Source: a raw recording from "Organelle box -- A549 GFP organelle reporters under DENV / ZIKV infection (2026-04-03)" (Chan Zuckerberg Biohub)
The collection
Live human lung adenocarcinoma A549 cells, each well carrying one GFP-tagged organelle marker, were imaged in 3D every 6 hours on a spinning-disk confocal in two uninfected wells, a Dengue virus well and a Zika virus well. It is a systematic collection, and nobody chose this field for what it shows, so it may be uneventful.
What is filmed: one field of Zika well D5 (9 fields filmed with this marker; fields may overlap and are not independent replicates). Left, GFP-tagged GOLGA2, a Golgi apparatus marker, as a maximum projection that may not span the full cell depth; gamma 0.7, fixed contrast, brightest parts can saturate. Right, label-free phase of the same field, one plane. Scale 0.352 µm per pixel. There are only 4 frames, at 0, 6, 12 and 18 h after the first; filming began a few hours after virus was added, exact delay and dose not given. No channel reports which cells are infected. Cells can move, divide or detach unseen between frames. Bleaching, drift and focus are uncorrected.

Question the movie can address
Do the distribution and brightness of the Golgi marker, and the shape and number of the cells, change or stay the same over 18 h in the Zika virus well, and how does this compare with the Dengue and uninfected wells?

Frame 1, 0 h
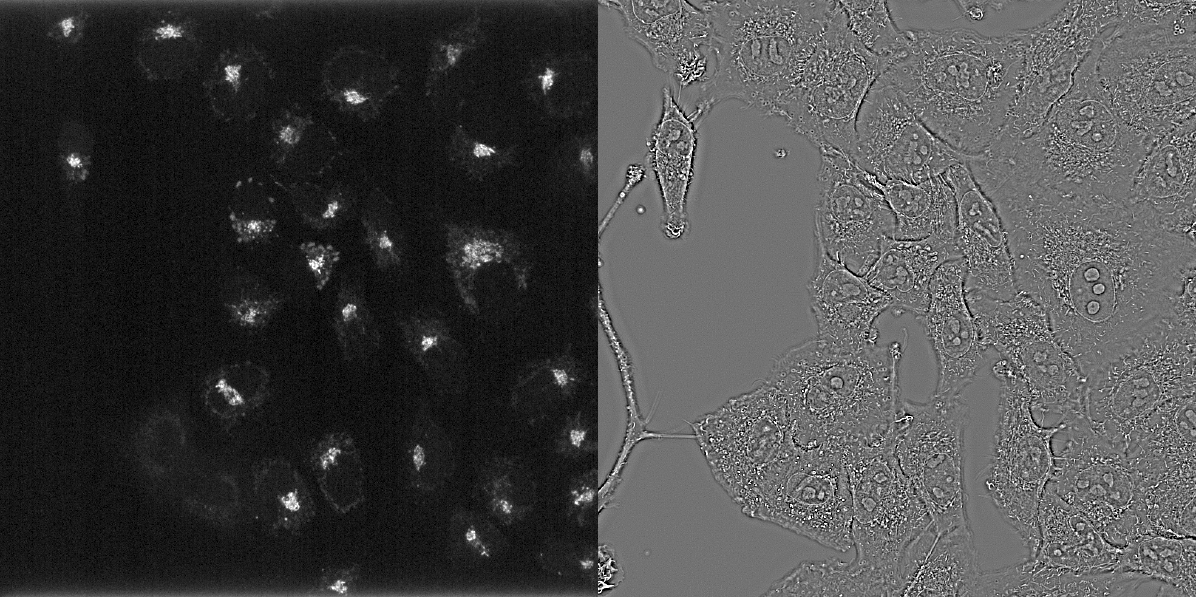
These A549 lung epithelial cells carry GFP-tagged GOLGA2 (GM130), a matrix protein on the cis face of the Golgi, where it helps tether vesicles arriving from the ER and link stacks into a ribbon. Dynein normally gathers that ribbon along microtubules near the centrosome, beside the nucleus. From other work, Zika virus replicates on remodelled ER membrane, buds into the ER lumen and leaves through the Golgi, where its glycans are trimmed and furin cleaves prM. The experiment asks whether this traffic, or the stress of infection, reorganises the Golgi.

Most cells still hold a compact Golgi, a single bright cluster on one side of the nucleus. A few differ. Two neighbours in the centre carry coarse, fainter bodies around a bright core; these bodies sit on refractile granules visible in phase, so they are probably lysosomes or storage granules holding trapped marker or autofluorescence, not broken Golgi. One very large cell with prominent nucleoli has a broad, loose Golgi. At the edge of the sheet, two cells show only a dim perinuclear haze, perhaps from low expression or a Golgi outside the projected depth. Infection cannot be assigned to any of these, since such variation could predate the virus. The cells are spread and mostly attached in a sheet beside open substrate, where one spindly cell stands alone, and there is no widespread rounding or death.

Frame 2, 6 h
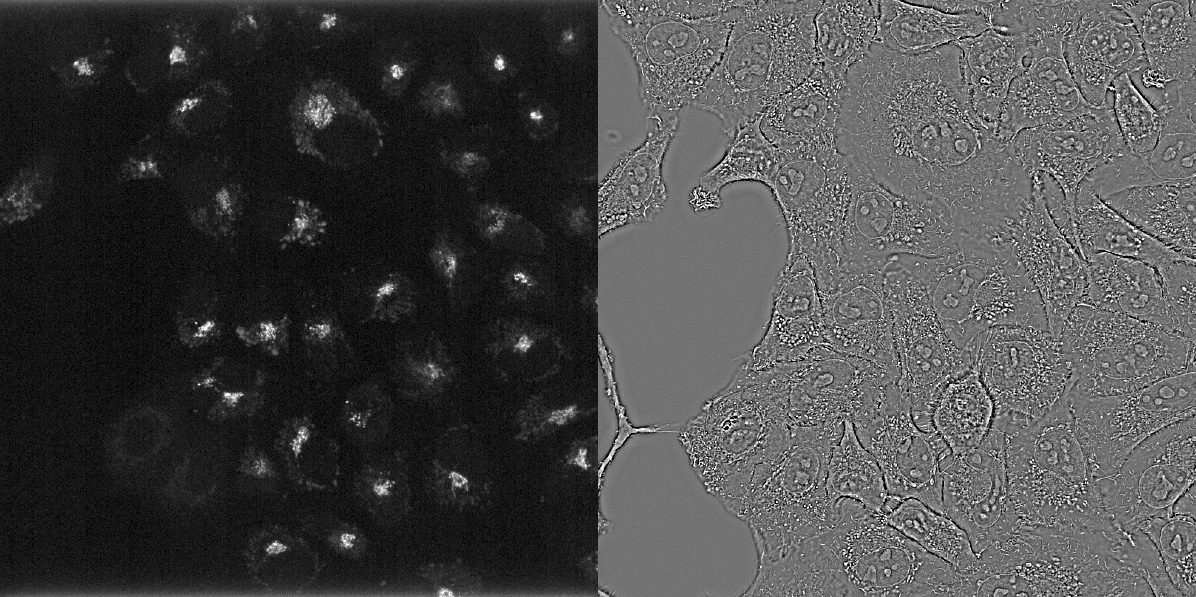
The epithelial sheet is closing up while most of its cells keep an intact Golgi. The clefts between cells seen at 0 h have filled, bare substrate falls from about 23% to 14% of the field, and the lone spindly cell has probably joined the margin, where a cell now trails a blunt protrusion. Migration and spreading explain this; division may contribute, but none was caught. GOLGA2 still gathers mainly in one juxtanuclear cluster per cell, of unchanged median spread, so there is no general ribbon dispersal so far.

One cell in the lower centre has drawn in and become refractile, and its GOLGA2 is now loose puncta over a faint haze. It could be near mitosis, when CDK1 phosphorylates GM130 and the ribbon comes apart, but stress or early death would also fit, and no condensed chromosomes are clear. Two central cells, possibly the same pair, still have coarse bodies around brighter cores, again lying on refractile granules, which keeps the reading of a stable granule store rather than a breaking Golgi. The dim marginal cells remain dim. Persistent variation like this cannot be assigned to Zika.

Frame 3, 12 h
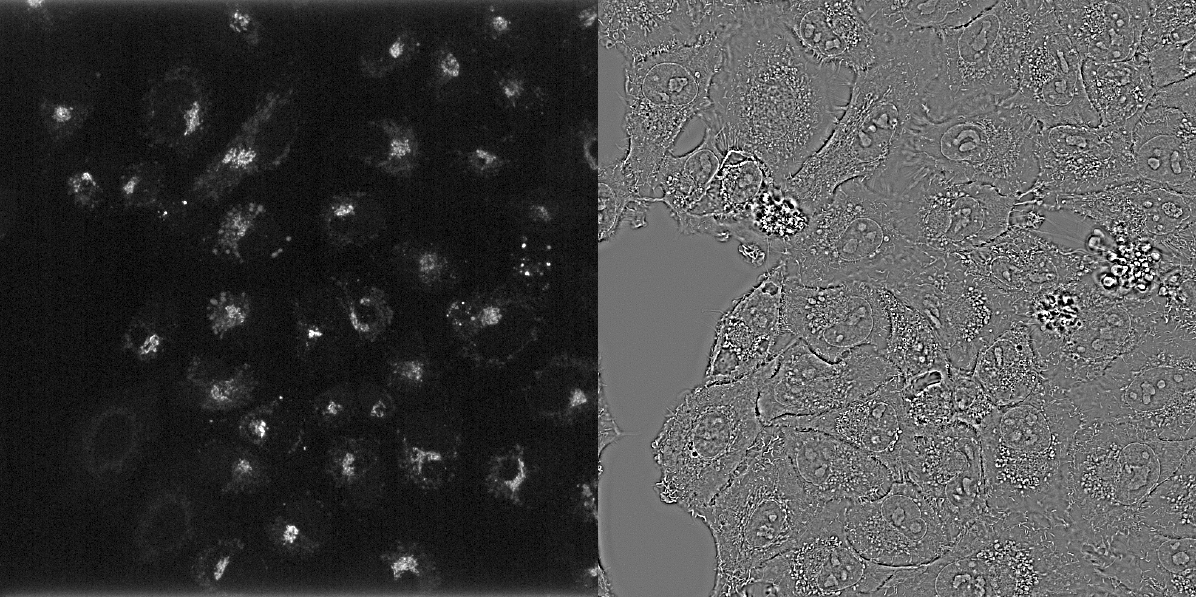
Some cells are now dying, while most of their neighbours keep an organised Golgi. Three clusters of refractile, blebbed bodies have appeared, one at the sheet margin and two within the right side. They resemble apoptotic cells or their remains, and GOLGA2 there is a few discrete bright puncta, as when caspases cleave golgins in other systems (PMC4635215). One cluster overlaps a cell whose own Golgi is still compact, so it may be debris lying on it or being engulfed. Zika is a possible cause, but nothing here marks infected cells and some turnover is normal.

In at least two living cells the Golgi has opened into an arc around a juxtanuclear zone. One was followed from 6 h, when its Golgi was a compact cluster beside the nucleus; now the ribbon bends round a smooth, finely textured area, and faint signal on coarse granules completes an apparent ring. In other human cells, Zika builds a doughnut-shaped ER compartment around the centrosome and the Golgi spreads over its surface (PMC13517270). That would fit, but so would a moved centrosome or a vacuole.

The drawn-in cell from 6 h was probably in mitosis: close to its former position now lie two small neighbouring cells with small Golgi clusters, as expected of daughters rebuilding theirs.

Two central cells keep their granule-associated coarse bodies, and the dim marginal cells still show only perinuclear rings.

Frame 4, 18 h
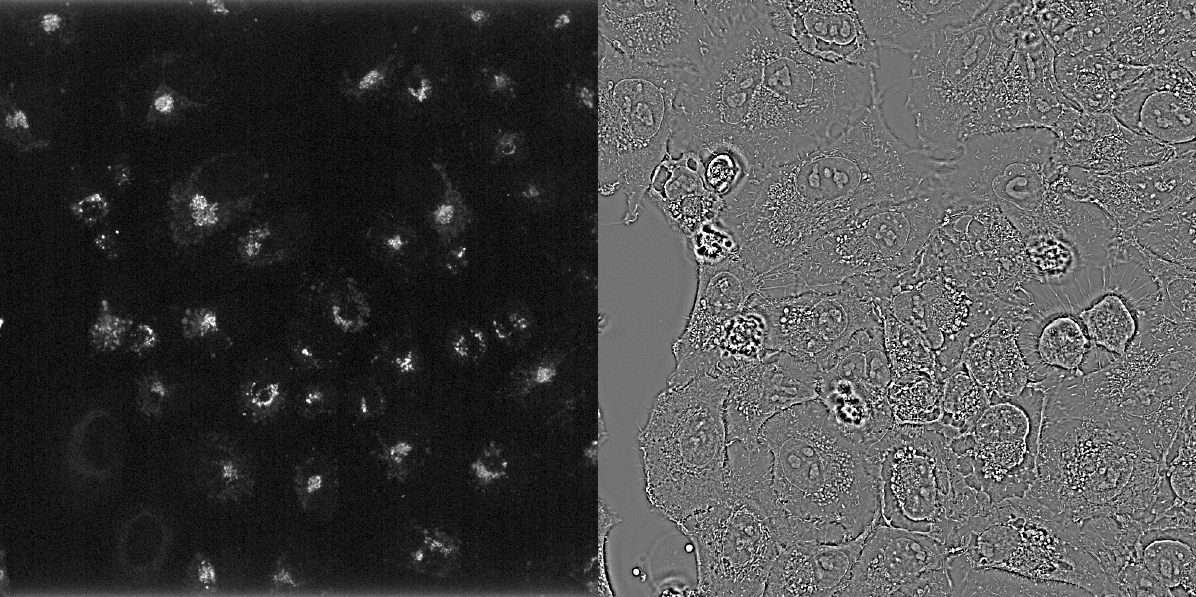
A cell has almost certainly just divided. On the right, two rounded cells sit side by side, tethered by radiating retraction fibres, the adhesive strands left when a spread cell rounds up. In each, GOLGA2 forms a ring of separate puncta, as expected when a ribbon disassembled in mitosis is being rebuilt; uninfected pairs show similar scattering. Some cells are therefore still cycling.

Injury is spreading. At least four cells in the lower centre have pulled in their edges and now have thick, bright outlines, two of them near the probable daughters from 12 h. Nucleoli remain visible in some, which argues against mitosis there; early virus-induced contraction, crowding and stress are all possible. Their Golgi stay clustered, so cell shape changes before the Golgi breaks up. About five refractile, blebbed bodies lie near the margin and among central cells, with scattered GOLGA2 puncta. One overlaps a bright curved Golgi in a neighbouring cell, perhaps pushed aside by debris. Three uninfected fields hold at most two such bodies at any time, so this death is probably above normal turnover.

The cell whose Golgi opened by 12 h still has its arc around a smooth juxtanuclear zone, with no corpse on it, and other Golgi are now arcs or small rings. One central cell still has coarse granule-associated bodies; its probable partner shows a looser Golgi. The dim marginal cells remain dim. Most Golgi stay juxtanuclear, so over 18 h this field shows local reshaping, not general dispersal.

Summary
A549 cells gather GOLGA2-positive cis-Golgi stacks beside the nucleus, normally by dynein transport toward the centrosome. Zika virus, which buds into the ER, must pass through this Golgi to leave the cell. At 0 h most cells hold one compact cluster; two central cells also carry coarse bodies that sit on refractile granules, and two marginal cells show only a dim haze. By 6 h the sheet has closed most of its clefts, probably by spreading and migration, and one refractile cell has loose GOLGA2 puncta. At 12 h two small Golgi clusters lie close to its former position, so it had probably divided. By then three blebbed, refractile bodies with isolated puncta mark cell death, and in at least two living cells the Golgi has opened into an arc around a juxtanuclear zone. At 18 h there are about five such bodies, several central cells have contracted, and a rounded pair tethered by retraction fibres has almost certainly just divided. Most cells stay attached, with a juxtanuclear Golgi.

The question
Over 18 h the Golgi marker here is reshaped in some cells but not generally dispersed: median cluster spread stays near 3.1 to 3.2 µm. Signal per Golgi falls by about a quarter, but by 3 to 32% in three uninfected fields, so no loss can be tied to Zika. Golgi scatter in the probable mitosis, the divided pair and the dying bodies. Bare substrate falls from about 23% to 6%; net cell number is unreliable because cells cross the field edges.

Compared with other wells, the clearest difference is death. Blebbed bodies rise here and in a second Zika field and one Dengue field from 12 h, while three uninfected fields from two wells never hold more than two. Uninfected cells also pack tighter Golgi as they crowd (median spread 2.5 to 2.8 µm at 18 h, against 3.2 to 3.5 µm in the Zika and Dengue fields, all about 2.9 to 3.2 µm at the start). This fits a virus effect: in A549, Zika at one infectious unit per cell starts rounding cells about 24 h after infection (PMC9431523). But each virus fills one well, few fields were compared, infection is unmarked, and the Golgi difference is small.

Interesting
First, one central cell's Golgi is compact at 6 h and an arc around a smooth juxtanuclear zone at 12 and 18 h, with no obvious corpse on it; a second cell shows a similar arc at 12 h. In other human cells Zika builds a doughnut-shaped ER compartment around the centrosome, with the Golgi spread on its surface (PMC13517270); centrosome repositioning or a vacuole would also fit. The reshaping is fairly sure, its cause is low confidence. Staining for viral envelope or NS3, GM130 and tubulin would test it.

Second, refractile bodies overlap living cells at 12 and 18 h, so neighbours may be engulfing corpses, a possible route for viral material. Overlap is clear, but uptake is doubtful: a cell covered at 12 h lies where the divided pair sits at 18 h, and no corpse lies on that pair. Frequent 3D imaging with a membrane dye, a caspase reporter and a pH-sensitive corpse label would test it.

Third, two neighbouring marginal cells keep only a dim perinuclear ring in all four frames. Uninfected wells contain similar dim cells, so these are probably low expressors, perhaps sisters, and a viral Golgi defect is unlikely. GM130 antibody and unlabelled control cells would decide.

